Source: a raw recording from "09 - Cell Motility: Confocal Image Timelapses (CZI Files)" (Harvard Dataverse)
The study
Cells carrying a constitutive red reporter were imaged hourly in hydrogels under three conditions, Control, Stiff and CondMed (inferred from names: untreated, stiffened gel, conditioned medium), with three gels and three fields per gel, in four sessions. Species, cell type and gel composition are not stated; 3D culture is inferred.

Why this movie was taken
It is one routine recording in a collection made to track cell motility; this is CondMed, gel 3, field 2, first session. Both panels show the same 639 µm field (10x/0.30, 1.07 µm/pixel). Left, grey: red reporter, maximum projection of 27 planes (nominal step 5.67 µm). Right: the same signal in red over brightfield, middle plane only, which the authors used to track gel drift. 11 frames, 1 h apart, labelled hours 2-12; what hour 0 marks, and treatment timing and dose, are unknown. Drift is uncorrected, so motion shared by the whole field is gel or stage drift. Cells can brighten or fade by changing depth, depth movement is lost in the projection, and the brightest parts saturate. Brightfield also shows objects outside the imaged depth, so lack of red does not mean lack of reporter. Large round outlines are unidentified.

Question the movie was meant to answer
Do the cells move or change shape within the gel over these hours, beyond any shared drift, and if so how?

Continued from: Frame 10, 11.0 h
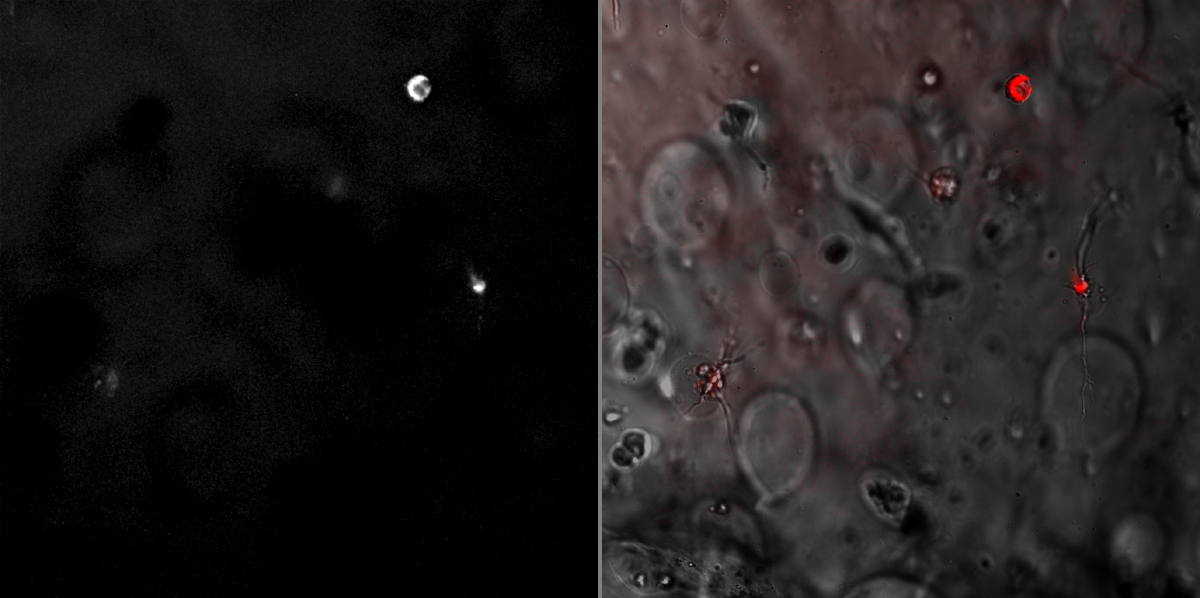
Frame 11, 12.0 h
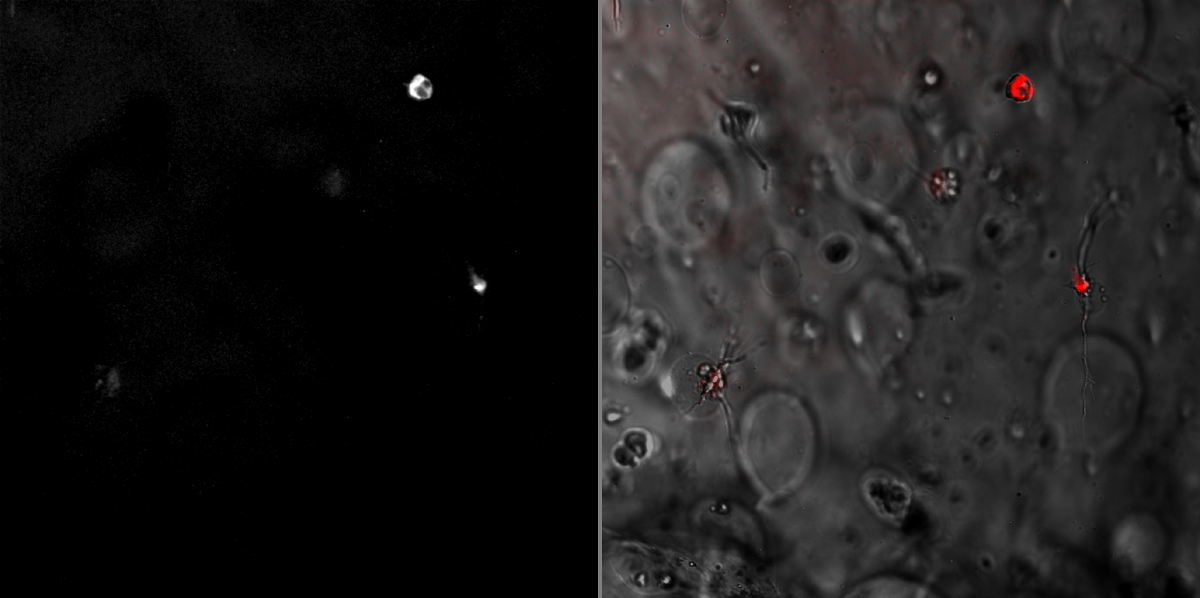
The dark elongated cell completes a clear advance. Its rear edge moves on by about another 12 µm, and its dark body now fills much of the path that its thin leading process marked at 7 h. Since 6 h the rear has moved about 50 µm, some 8 µm per hour on average and faster at the end, while neighbouring bodies shift by only a few micrometres. It is probably a migrating cell, though it shows no reporter and depth movement cannot be excluded.

The spiky cell stays anchored. Its former main arm has gone; the arm on the opposite flank keeps nearly the reach it had at 11 h, and its fainter look may reflect the drop in haze. The body and both long processes keep their places.

The dark cell with the kinked process still has a lobed, pale body, and its process is again distinct right up to the body. A thin reporter streak shows along it despite the dimmer field, which supports it being a labelled cell. The compact cell becomes more faceted, with two dark compartments and a short nub but no arm. The granular cell shows coarser, more separate granules, with reporter mostly on one side as at 2 h. The dim branched cell keeps its remaining arms.

Over these ten hours, then, the reporter-positive cells reshape arms and cortex in place while one unlabelled-looking cell travels. None of this can be attributed to conditioned medium from one field.

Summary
A cell held in a 3D gel must extend protrusions, grip the matrix and pull its body after them. In this field most cells show only the first step, but one appears to complete the sequence. The dark elongated cell, which shows no reporter, shifts its bulk forward between 2 and 6 h, sends a thin leading process ahead from 6-7 h, and then brings its rear up about 50 µm by 12 h, fastest in the last two hours.

The spiky cell already has a 140 µm process and several reporter-filled arms at 2 h. Its main arm shortens at 3 h, reaches out again at 4-6 h, loses its tip by 7 h, is a stub at 10 h and does not return, while a broader arm on the opposite flank persists. Meanwhile its shorter process lengthens in steps, from about 45 µm at 2-4 h to 60 µm at 5 h and 100 µm at 10-12 h, where it meets a rounded object, leaving the cell more bipolar. The long process keeps its course, probably as a stable anchor. The dim branched cell loses one round-ended arm from view by 7 h and holds the rest. The granular cell stays round, roughening briefly at 4 h. The compact cell never spreads, though it bulges at 8 h and its internal reporter pattern varies. Actin assembly and actomyosin contraction probably drive these changes, but neither was imaged.

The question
Yes, beyond a shared drift of about 5 µm, cells change shape and at least one probably moves. No reporter-positive cell clearly travels: after drift is removed, the spiky and compact bodies stay within about 2-3 µm. The spiky cell instead exchanges arms and lengthens a process. Other work has seen fibroblasts in fibrin extend and retract arms equally without moving the body, perhaps for lack of traction (PMC4623072); whether that applies here is unknown. The dark elongated cell moves along its axis at roughly 8 µm per hour between 6 and 12 h. The answer is partial. Few cells can be followed, hourly frames miss faster cycles, movement in depth is lost, and changing haze alters how much of a thin arm is seen. One Control field from the same session also has spread cells that keep their places and the same rise and fall of haze, so staying put is not peculiar to conditioned medium; an effect on motility would need all fields compared.

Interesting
The dark elongated cell advances front first and rear later. I am moderately confident that it migrates, because both ends move in the same direction while neighbours do not; it could still be one cell tilting, or two cells at different depths. Brightfield z-stacks and a membrane dye would test it, and a matrix-protease inhibitor would show whether it follows an existing path or cuts one.

The spiky cell goes from several arms to two long opposed processes plus one diffuse arm, with the growing tip ending at another object. This could be polarisation before migration, stable anchoring, or contact with a neighbour. I am moderately confident of the shape change, but not of its meaning. Longer imaging with an actin reporter, with and without a myosin inhibitor, could separate these.

The compact cell's interior is most evenly filled with reporter at about 3-5 h and shows two dark compartments by 10-12 h. Vacuole formation or surface folding could explain this; confidence is low given saturation. Unsaturated high-resolution stacks with vacuole and viability dyes would help.

